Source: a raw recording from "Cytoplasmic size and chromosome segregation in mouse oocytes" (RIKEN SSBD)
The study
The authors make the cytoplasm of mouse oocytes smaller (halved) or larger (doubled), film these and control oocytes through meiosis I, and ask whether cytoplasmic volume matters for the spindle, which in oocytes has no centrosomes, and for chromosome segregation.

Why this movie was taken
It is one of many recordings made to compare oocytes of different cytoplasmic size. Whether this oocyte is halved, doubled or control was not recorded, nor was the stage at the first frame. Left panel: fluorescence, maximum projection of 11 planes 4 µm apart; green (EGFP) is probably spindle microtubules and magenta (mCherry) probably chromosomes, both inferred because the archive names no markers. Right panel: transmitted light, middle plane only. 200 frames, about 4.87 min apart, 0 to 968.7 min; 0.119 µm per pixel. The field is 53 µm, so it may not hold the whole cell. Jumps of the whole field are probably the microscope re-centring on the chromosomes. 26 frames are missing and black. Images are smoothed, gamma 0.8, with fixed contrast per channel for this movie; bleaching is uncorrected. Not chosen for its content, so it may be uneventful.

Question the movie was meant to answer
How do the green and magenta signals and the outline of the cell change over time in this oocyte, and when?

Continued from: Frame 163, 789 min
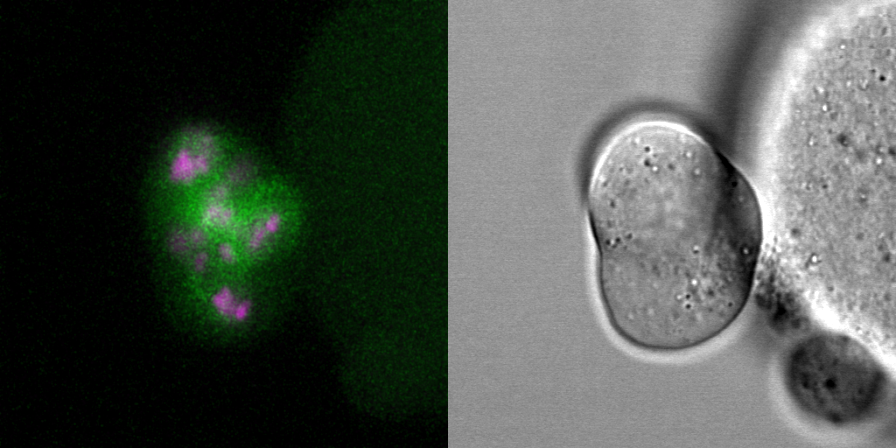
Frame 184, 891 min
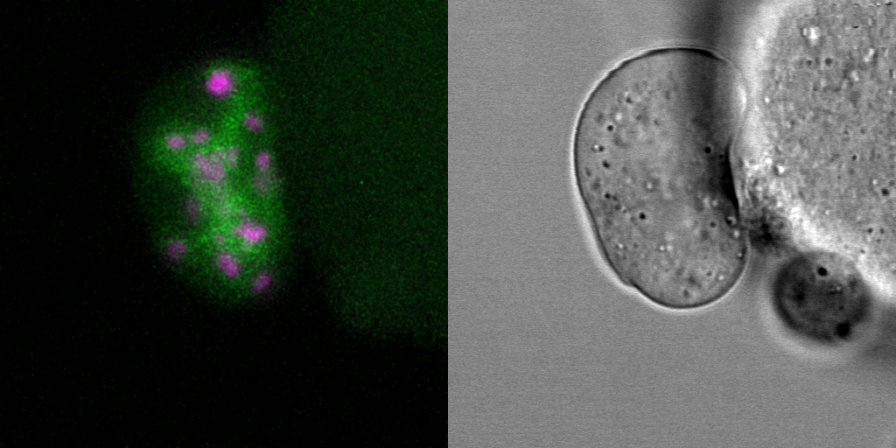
The polar body attempts to constrict, then relaxes without dividing. Its shallow furrow becomes a waist between two unequal lobes, with a faint line crossing between them from 793 min. The line comes and goes but is clear at 793 to 803, 828 and 857 to 862 min, and notches show on both sides around 813 to 823 min; the waist never falls below about 15 µm. By 876 min the line is gone and the waist has opened, and at 891 min only a bean-shaped outline with a small notch remains. An actomyosin ring probably assembled without a stable central spindle to anchor it. This supports abortive cytokinesis over progressive fragmentation, although rotation could exaggerate the furrow's loss.

The chromosomes gradually loosen from clusters into many separate compact bodies, most of them resolved by 857 min, and their spread widens slowly from about 21 to 24 µm. They occupy both lobes but form neither a plate nor two clean sets, so this is scattering rather than ordered anaphase. Microtubules persist throughout as irregular arms, one reaching toward the free cortex at 857 min. Persistent condensation without a nucleus argues against a return to interphase.

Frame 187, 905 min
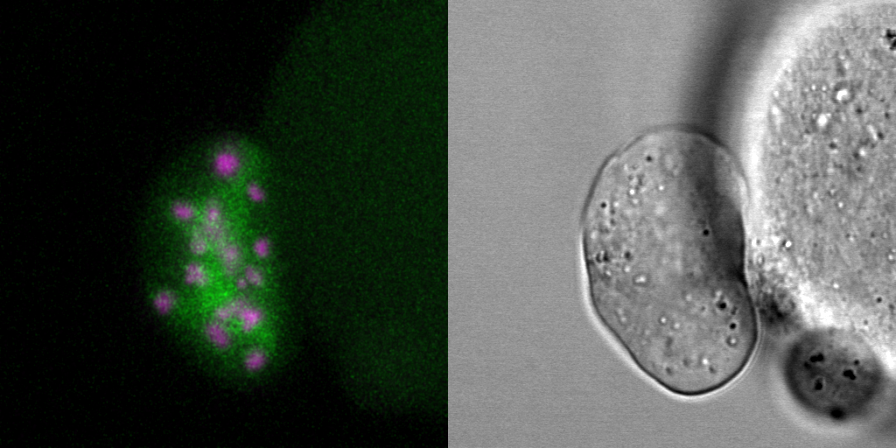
The polar body has settled into a stable but disordered, M-phase-like state after its failed constriction. Its chromosomes remain separate, compact bodies whose end-to-end spread stays near 24 µm, so the scattering seen since 808 min has largely stopped. Most keep their neighbours. A few move, with one on the free-cortex side shifting about 4 µm relative to the brightest body and the central cluster looking looser by 905 min. Motors or changing microtubule contacts could cause this, as could slight rotation.

Microtubules persist as an irregular mesh, somewhat denser among the central and lower chromosomes by 905 min. This could be local bundling, but no poles, plate or central spindle form.

The dent facing the oocyte looks deepest at 896 min and then shallows, while the small notch on the free side flattens. No furrow crosses the cell, which fits continued cortical relaxation rather than a second division attempt, although focus changes affect these outlines. No nucleus appears.

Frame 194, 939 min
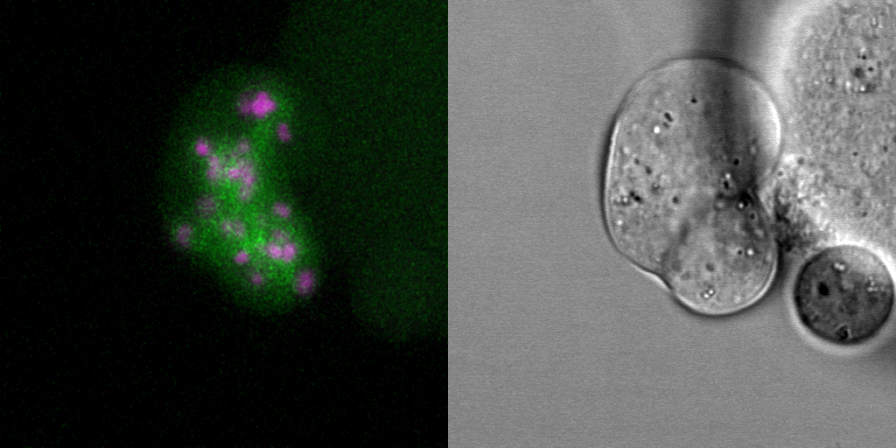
The polar body is contracting again, pinching into two unequal lobes about an hour after its first furrow reached its peak. A cleft facing the oocyte sharpens at 915 min and softens by 925 min. By 930 min it is deep, and a notch has returned on the free side. At 939 min both indentations remain, with a faint curved boundary between them, so the stable relaxation suggested at 905 min did not last. Renewed actomyosin contractility is probably responsible, in a cortex that can constrict repeatedly without completing division; rotation or overlapping lobes could exaggerate the furrow. The waist is still roughly 15 µm wide, so this is not fragmentation.

The chromosomes do not divide with the cortex. They stay compact and scattered in both lobes, their spread only falling from about 24 to 22 µm, possibly through tilt. Microtubules remain an irregular mesh crossing the waist, without a central spindle, so the furrow again lacks ordered anaphase to guide it.

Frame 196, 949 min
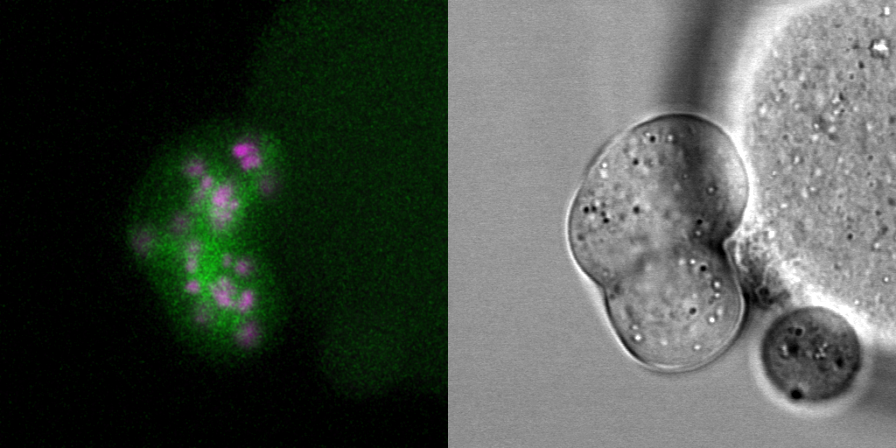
The polar body keeps its second constriction but does not deepen it. Its two indentations persist, yet the waist stays about 16 µm wide and the whole cell about 31 µm long, so the contractile ring seems stalled rather than closing. The lobes do become more equal: the smaller one enlarges as the larger shortens, and the boundary between them lies nearer the middle. Cytoplasm may be flowing through the open waist while the contractile band shifts, but the polar body also turns by roughly 10 to 15° and different vesicles come into focus, so part of this could be a new view of the same shape.

The chromosomes mostly keep their neighbours and a 22 µm spread, turning with the cell. Several still lie at or beside the waist, among the densest microtubules. This is an irregular mesh, not the chromosome-free bundle of a central spindle, so the furrow still probably lacks the midzone signals that normally sustain ingression.

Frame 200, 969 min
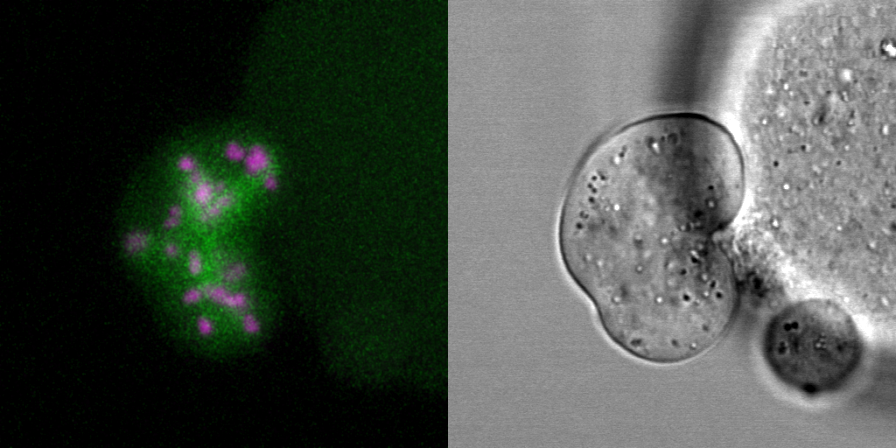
The polar body releases its second constriction without dividing. The furrow still tightens slightly at 954 min, to roughly 14 to 15 µm, and a boundary crosses the cell through 959 min. By 964 min that boundary is gone and the waist is about 17 µm wide, leaving a bean shape with a cleft toward the oocyte and a notch on the free side. Contractile tension probably fell within about 5 min, although rotation or refocusing could exaggerate this. Two contractions that both relax fit repeated abortive cytokinesis better than fragmentation.

The chromosomes do not sort with the cortex. They remain compact and scattered in both lobes and at the waist, with only small regroupings, and their spread of about 20 to 22 µm could reflect tilt. The microtubules stay an irregular mesh without poles or a central spindle, probably leaving the ring no stable midzone to sustain it.

The movie ends with no nucleus in the polar body and no detectable chromosomes in the smaller sphere. The oocyte's meiosis II spindle remains out of view, so continued arrest is unconfirmed.

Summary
This mouse oocyte passes from prophase I arrest to a second meiotic spindle. Its nucleus breaks down between 29 and 34 min. Microtubules appear around the condensed chromosomes at 49 min and are dense by 63 min, probably assembled without centrosomes. Between 136 and 219 min they become a bipolar spindle, nearly 30 µm long, with chromosomes around its middle. Alignment tightens by 258 min but loosens repeatedly until 477 min, probably as attachments are corrected under checkpoint restraint. Meanwhile the spindle's centre moves in steps from near the cell's centre to about 10 µm from the cortex.

The homologues separate between 477 and 482 min, and the cortex protrudes by 487 min. Microtubules narrow into a bridge to the polar body by 506 min, thin mainly on the oocyte's side, and the last thread disappears between 560 and 570 min; abscission itself is never seen. Without forming a visible nucleus, the oocyte regrows microtubules by 579 min and has a metaphase II-like plate from 638 min. This spindle leaves the field by 735 min.

The polar body also builds microtubules, but its chromosomes stay scattered. It constricts twice, around 793–862 and 930–959 min, and relaxes without dividing.

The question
The movie answers this partly. The order and timing of meiosis I are clear to within a few frames. The presumed microtubule marker goes from diffuse with foci (0 min) to a shell around the chromosomes (49–63 min), a spindle (219 min), a central spindle (487–497 min), a bridge (506–560 min) and a new spindle (579–638 min). The presumed chromosome marker goes from a nucleolar rim (0 min) to rods, two sets (482 min), then an oocyte plate and scattered polar-body chromosomes (789, 969 min). The visible outline stays smooth until protrusions appear at 487 min; the polar body reshapes from 759–769 min.

Marker identities are inferred, the field is incomplete, frames are missing, and meiosis II is not followed to the end. One oocyte of unrecorded class cannot show what size does.

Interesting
1. The polar body furrows repeatedly without a plate or central spindle (793–862, 930–959 min). Its cortex may contract without midzone guidance. Roughly 17 to 22 chromosome bodies are distinguishable at 969 min, nearer the 20 dyads expected than 40 separate chromatids, although some overlap. Another oocyte in the dataset also keeps scattered, compact chromosomes in a polar-body spindle. Confidence is moderate. Imaging myosin, a Cdk1 sensor and kinetochores would test this.

2. Chromosomes leave the plate as late as 341–360 min, yet no laggard is visible from 482 to 497 min. This could reflect prolonged but successful error correction. Confidence is moderate, because tilt mimics loosening. Kinetochore tracking with Mad2, plus checkpoint inhibition, would separate these.

3. The visible outline fits a circle only about 61–62 µm across through most of meiosis I, against 70–80 µm reported for mouse oocytes [PMC4728387], or roughly half to two-thirds of the volume. Another oocyte in the dataset fits about 54 µm, and a third, with a visible zona, mostly 70–72 µm; their classes are also unrecorded. This oocyte may therefore be a halved one. Confidence is low, since oocytes vary and much of the outline lies outside the field. Whole-cell z-stacks or the authors' records would settle it.

